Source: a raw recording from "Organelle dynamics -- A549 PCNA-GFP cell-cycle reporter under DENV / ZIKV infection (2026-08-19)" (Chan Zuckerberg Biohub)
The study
Live A549 human lung adenocarcinoma cells with endogenously tagged PCNA-GFP, a reporter of S-phase replication foci, were left uninfected (well B2) or infected with Dengue (B3) or Zika virus (B4) at MOI 5, with 70,000 cells seeded per well. They were imaged in 3D on the mantis label-free and light-sheet microscope, 25 fields per condition.

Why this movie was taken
It is one Zika field in a collection recording organelle and cell-cycle dynamics under infection; it was not chosen for what it shows and may be uneventful. Left panel: PCNA fluorescence (white), a projection that may not span the full cell depth, reduced in size, gamma 0.55; the brightest parts can saturate. Right panel: label-free phase of the same field, one plane. 67 frames, 30 min apart, from 5 h to 38 h after infection; 0.227 µm per pixel. Contrast is fixed across the listed movies; bleaching, drift and focus are uncorrected. No channel reports which cells are infected. Virus was added before filming began. Fields of one well can overlap, so they are not independent replicates. Virtual-stain channels are not shown.

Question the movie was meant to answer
How do the PCNA signal, cell-cycle behaviour and cell appearance behave over time in a Zika-exposed culture, for comparison with uninfected and Dengue-infected wells?

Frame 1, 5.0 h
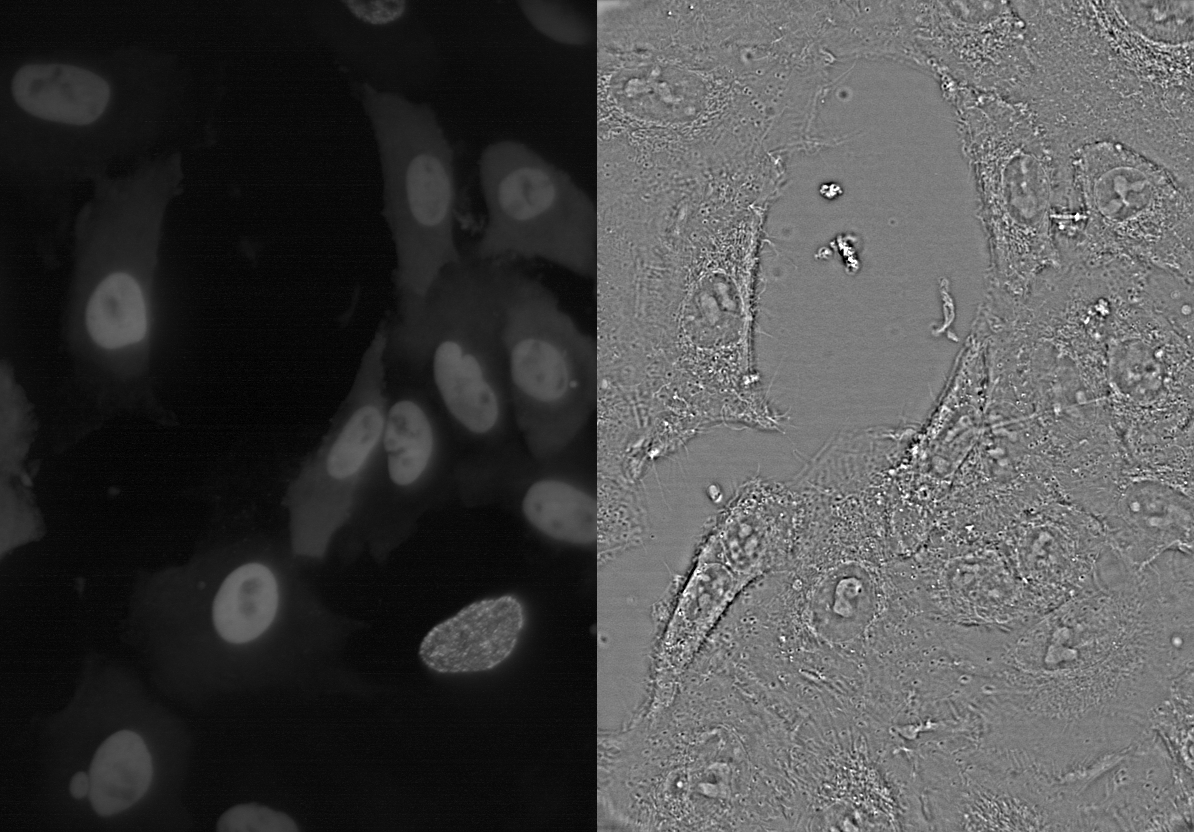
A549 lung carcinoma cells form a spread, nearly confluent sheet here, with an open gap that they could migrate or divide into. PCNA is the sliding clamp that tethers DNA polymerases. During S phase it is loaded at replication sites, so tagged PCNA gathers into foci, typically many and fine early, then perinuclear and perinucleolar, then few and large late. Outside S phase it is mostly diffuse, so a smooth nucleus could be in G1 or G2.

Zika replicates its RNA on remodelled ER membranes in the cytoplasm. The experiment asks whether exposure changes S-phase progression, division or survival. At 5 h, probably around the time of early viral translation and RNA synthesis, no change can be assigned to virus.

The population is asynchronous. Most labelled nuclei hold smooth PCNA that is excluded from nucleoli, while one nucleus near the lower edge of the labelled group is filled with fine foci, consistent with early to mid S phase; another at the top border also looks punctate. Several cells visible in phase, including the narrow pair beside the gap, have no detectable PCNA, so the reporter covers only part of the population. One nucleus carries a small satellite body, probably a micronucleus or bleb. The cells remain flat and attached, with no clear mitosis or widespread rounding.

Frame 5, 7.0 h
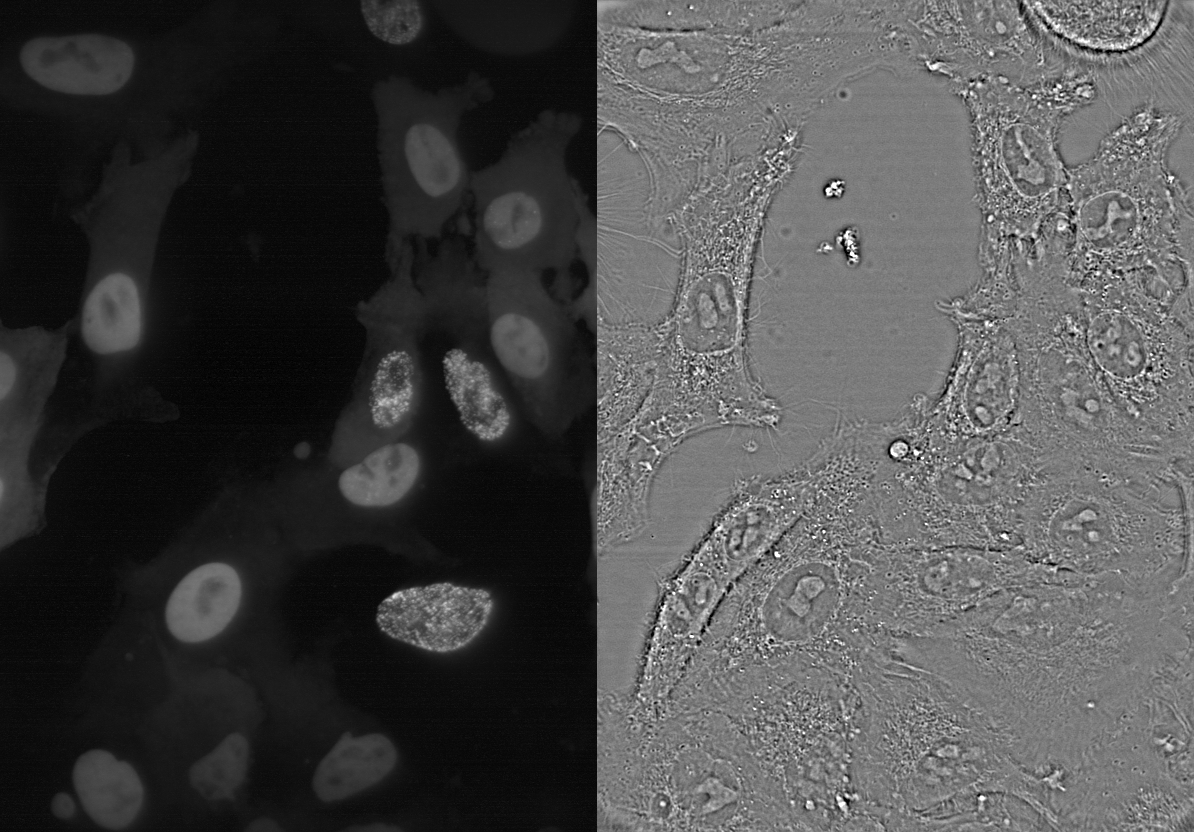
Two neighbouring cells beside the gap have started DNA replication. PCNA in one nucleus goes from smooth to punctate by 5.5 h and strengthens by 6 h; its neighbour shows faint foci at 6.5 h and many distinct ones by 7 h. The clamp is probably being loaded onto chromatin as origins fire. This direction places both cells in late G1 at 5 h. The folded nucleus next to them stays smooth, so entry is cell by cell, while the nucleus already in S phase keeps its foci throughout, with somewhat brighter ones by 7 h.

Division goes on at the same time. At the lower border a contracted cell has PCNA spread through its cytoplasm at 5.5 h; two separate bodies, one round on retraction fibres, take its place at 6 h, and by 7 h they are flat cells with dim, newly formed nuclei, probably daughters. At the top border, a cell loses its distinct nuclear PCNA at 6.5 h and is round with radiating retraction fibres by 7 h, probably nuclear-envelope breakdown and mitotic rounding, though the border cuts it off.

Exposed cells can therefore still divide and enter S phase, but their individual infection status is unknown.

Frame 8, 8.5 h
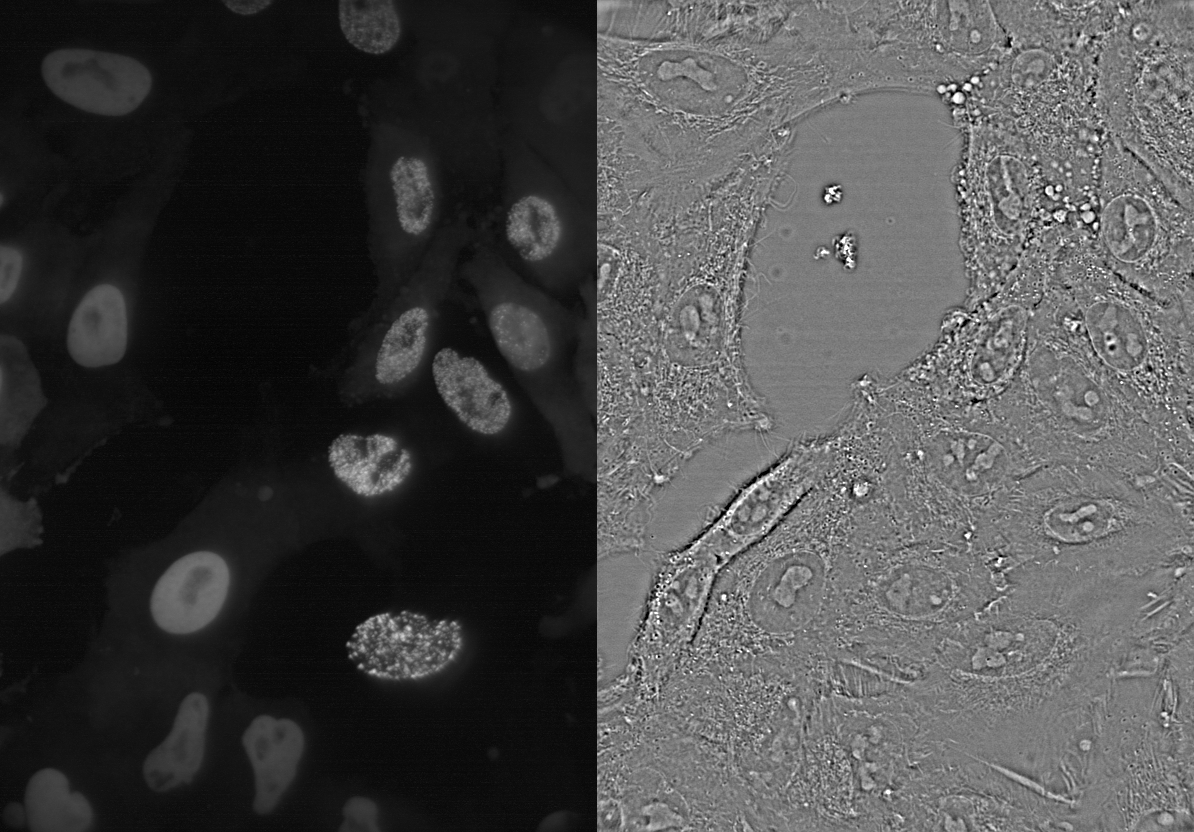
More cells are crossing from G1 into S phase. The folded nucleus, still smooth at 7 h, is full of bright PCNA foci by 7.5 h, and the two cells higher along the gap also become clearly punctate then, though one may already have been faintly speckled. Another neighbour turns granular only at 8.5 h, so it is a tentative entry. The nearby bright oval nucleus stays sharp and smooth, which argues against a focus change; it could be in G1 or G2. This clustering may reflect shared ancestry or chance.

In the nucleus that was replicating from the start, foci become coarser and better separated, with several along the rim, while the nucleoplasm between them darkens. Active replication sites are probably shifting from early toward mid S phase.

The rounded cell at the top border gives way to two adjoining rounded bodies at 7.5 h, then flat cells with faint nuclear PCNA, probably daughters respreading after division. Exposure has not blocked cycling across this field.

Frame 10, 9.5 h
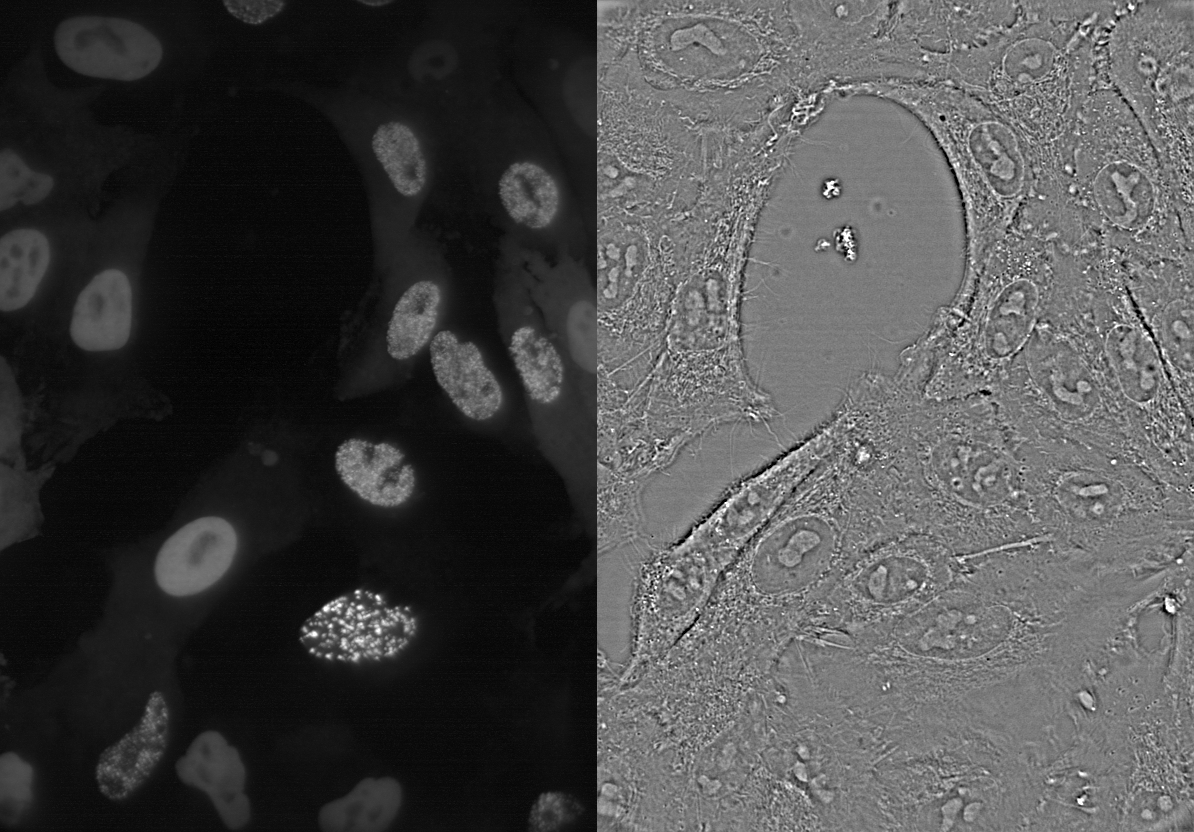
More cells are entering S phase. The neighbour called tentative at 8.5 h is confirmed: it fills with distinct PCNA foci by 9 h and keeps them at 9.5 h. Below the oval cell, an elongated nucleus is still smooth at 9 h but punctate at 9.5 h. This nucleus formed only at about 6.5 h, in one of the two cells that appeared after the lower-border division, so its G1 lasted just about 3 h. Its lobed neighbour, probably its sister, and the bright oval nucleus stay smooth. Sisters can thus differ, perhaps in the CDK activity or growth signals they inherit.

The longest-replicating nucleus is now probably in late S phase. Its foci grow steadily brighter and coarser, and at 9 h some form rings, probably around nucleoli or late-replicating heterochromatin. The darker nucleoplasm between foci suggests that more of the PCNA is chromatin-bound. Later entrants keep their finer, early pattern.

Beside the gap, a cell whose margin carried clustered vesicles or blebs now forms a smooth, thin arc along the opening. It has probably respread under tension, which argues against early death. Nothing here distinguishes a Zika effect from normal cycling.

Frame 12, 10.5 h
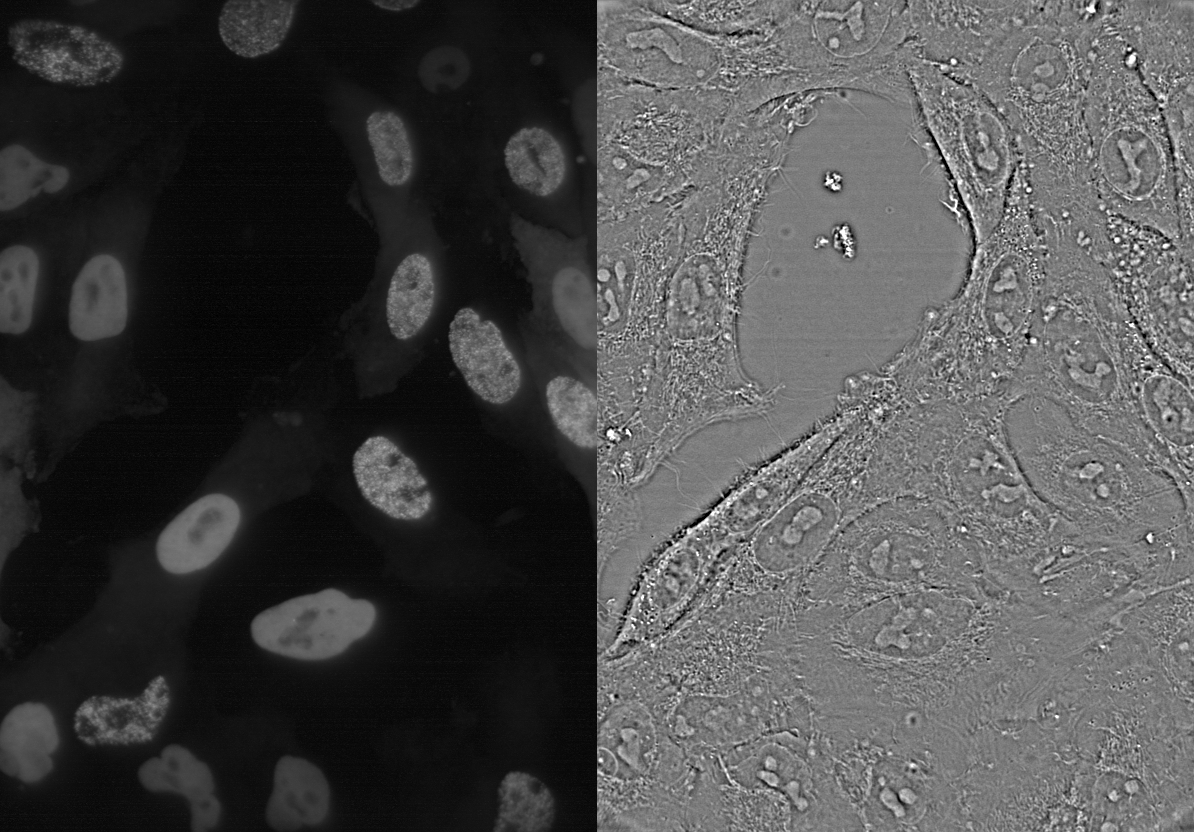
The longest-replicating cell finishes S phase and enters G2. Its nucleus is packed with bright PCNA foci at 9.5 h, keeps only scattered foci over a restored diffuse pool at 10 h, and is almost uniformly smooth except for its nucleoli at 10.5 h. Clamps are probably being unloaded as the last replicons finish, a step that in other work depends largely on the ATAD5 complex (PMC6546911, PMC10827553). The signal redistributes rather than disappears, and the nuclear outline and nucleoli stay intact in phase, so this is not mitosis or death. This cell was already replicating at 5 h, so its S phase lasted at least about 5 h.

Near the top corner, another nucleus goes from smooth at 10 h to punctate at 10.5 h, revealing a late-G1 cell entering S. The other replicating neighbours keep finer foci, and the bright oval nucleus remains smooth. In this exposed field, cells can both start and complete replication, though which are infected is unknown.

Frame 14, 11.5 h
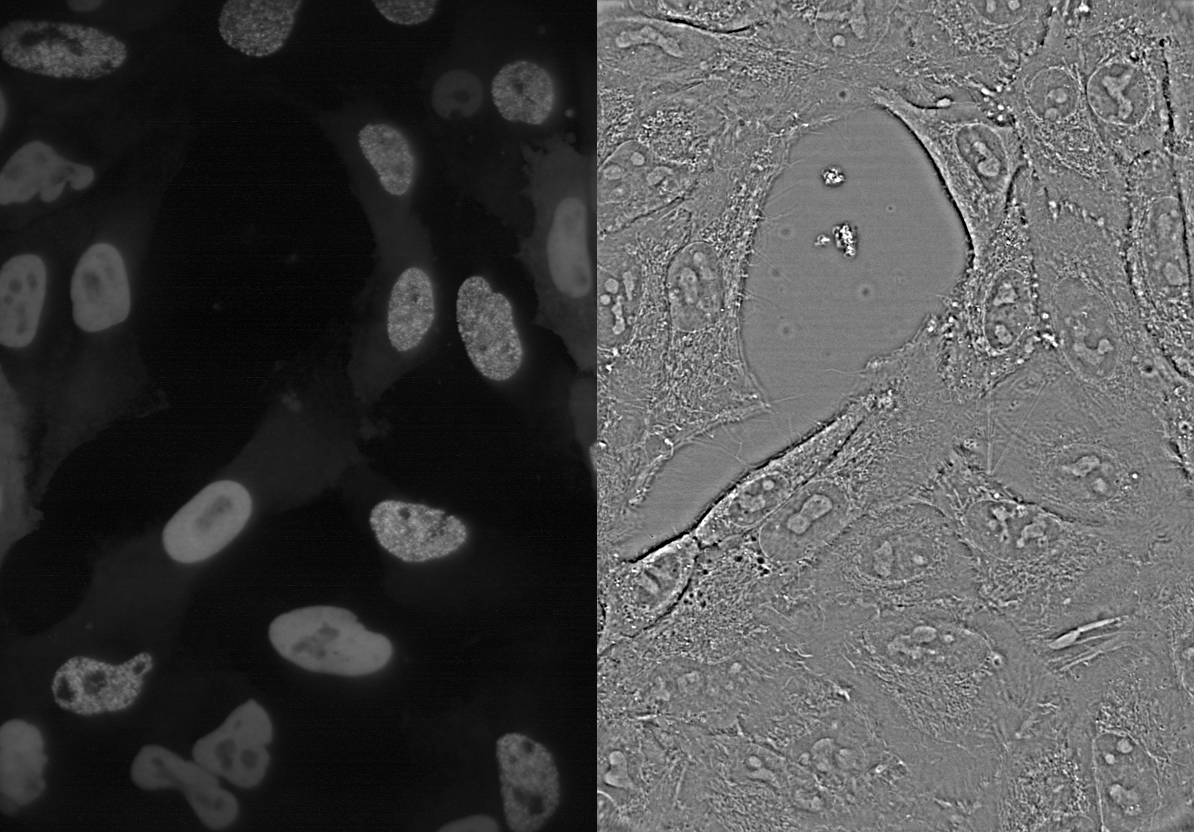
The cells already in S phase keep copying DNA, and the one that finished stays in G2. The replicating nucleus just above the G2 cell still holds PCNA in foci, which by 11.5 h are more sharply separated against darker nucleoplasm. Its replication is probably advancing, but the nucleus also changes from oval to wedge-shaped, so repacking or tilt may contribute. The G2 nucleus remains smooth with intact nucleoli for at least an hour, strengthening the reading that its clamps were unloaded for good. The bright oval nucleus also stays smooth, leaving G1 or G2 open.

The sheet is mechanically active. The cell lining the gap's upper side ruffles at 11 h, then spreads into a broad triangle with a taut edge by 11.5 h, while the cell at the lower end of the opening shortens. Below, a lobed nucleus narrows to a dumbbell with smooth PCNA inside each lobe, probably squeezed or folded by neighbours rather than dividing. I see no mitosis, death or recognisable Zika effect.

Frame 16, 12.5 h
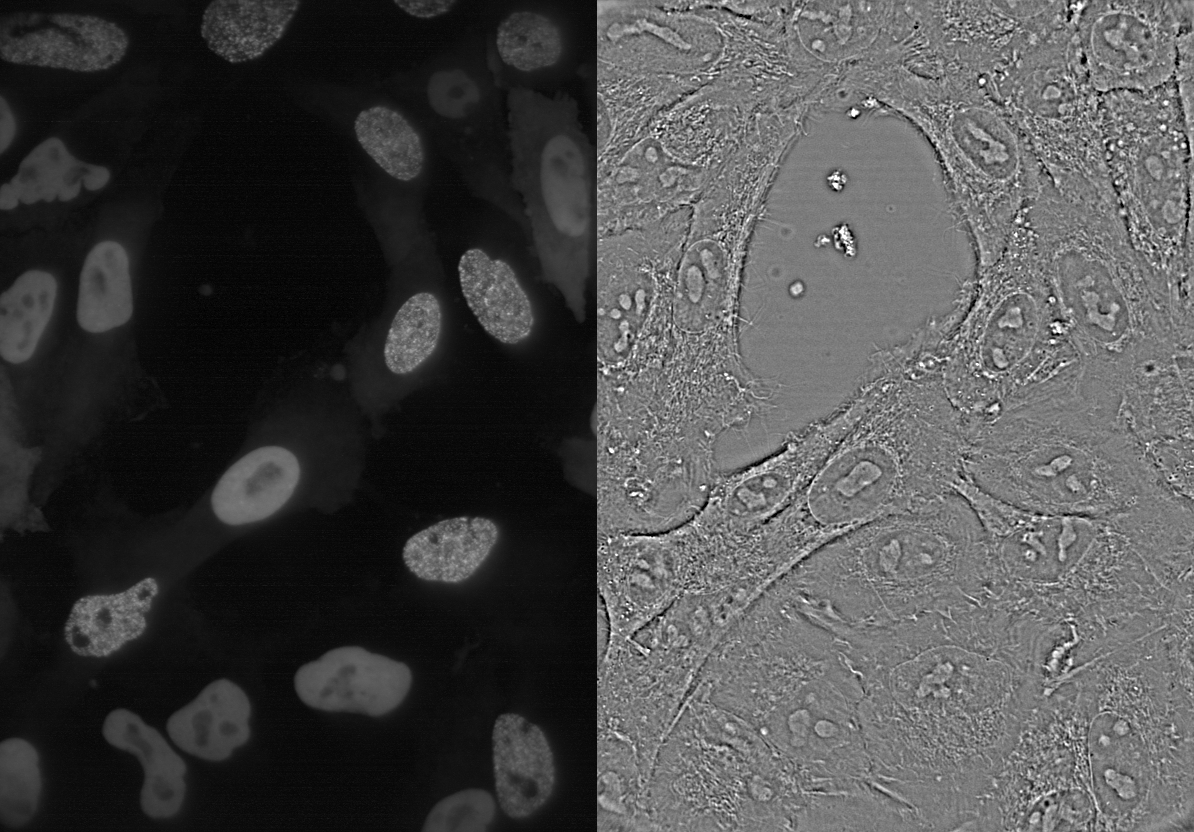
The sheet is closing part of its gap by cell spreading and crawling, without any visible division. The cell on the gap's left flank still leaves a narrow channel at 12 h, but by 12.5 h its advancing margin meets the cells opposite and seals the lower arm. The smooth oval cell moves along this border, its nucleus leading and its rear drawn into a long, straight tail, probably actomyosin-driven migration against lingering adhesion. At the gap's upper side, the taut edge softens and that cell's nucleus broadens, consistent with the cell flattening.

The replicating cells keep PCNA in foci, so S phase continues. The wedge-shaped nucleus rounds out again while staying punctate, which supports deformation or tilt as part of its earlier change. The G2 nucleus remains smooth, now for at least two hours, and the dumbbell nucleus stays joined, strengthening the case against division. The cells' attachment and motility argue against overt Zika damage, though infection status remains unknown.

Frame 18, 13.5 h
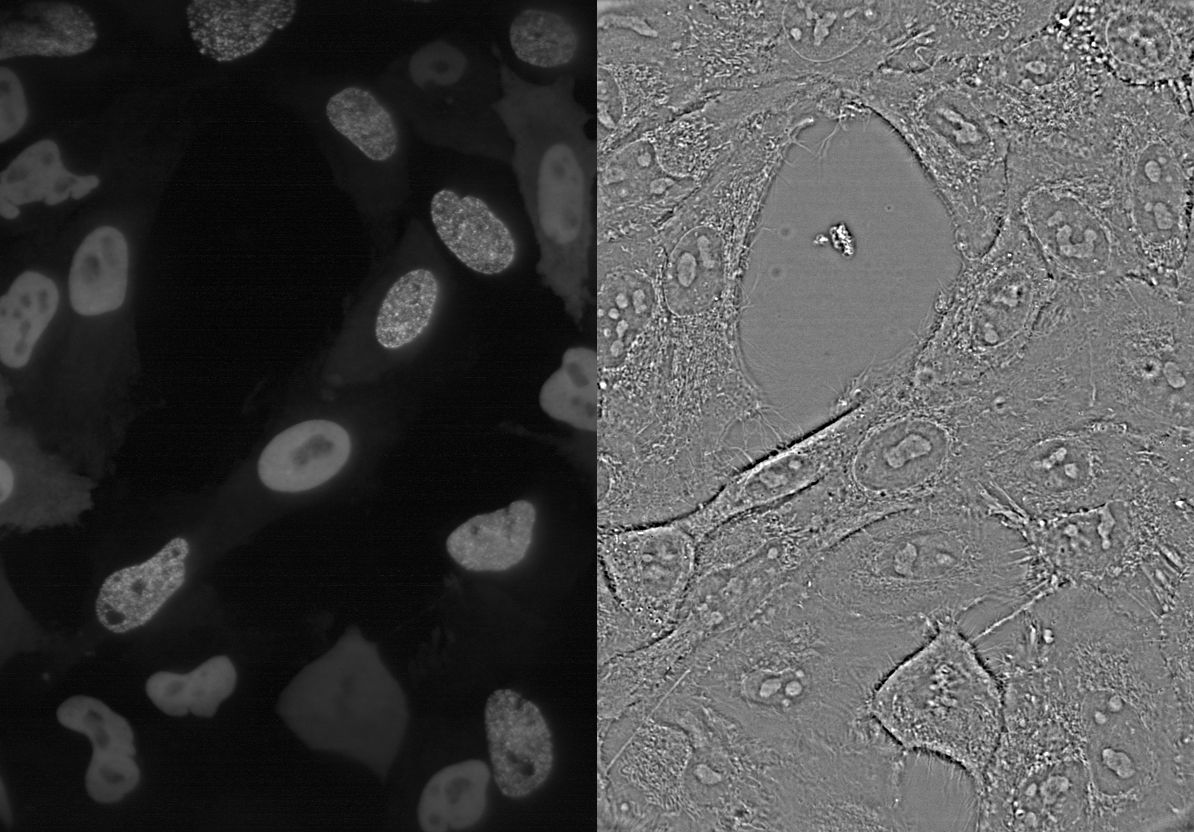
The cell that left S phase around 10.5 h has now entered mitosis, confirming G2 and placing the interval at about 3 h. At 13 h its nucleus is smaller and indented but still bounds the PCNA. By 13.5 h PCNA is spread dimly through the whole cell, while phase shows rod-like condensed chromosomes clustered at the centre, so the nuclear envelope has probably broken down and the cell is in prometaphase. Its margin pulls into a polygon held by taut fibres, exposing bare substrate below, as expected when adhesions are released for rounding. Attached chromosomes and sharp edges argue against death.

The wedge-shaped replicating nucleus above it loses much of its focus contrast, by roughly 40% from 12.5 to 13.5 h, yet stays more mottled than the truly smooth oval nucleus. Fewer clamps are probably loaded at each site, as when replication slows or sites become small and dispersed; S-phase exit is possible, but no sparse, bright late-S foci came first. Other replicating nuclei stay crisply punctate, which argues against defocus. The dumbbell nucleus stays joined. Virus exposure has not prevented mitotic entry here.

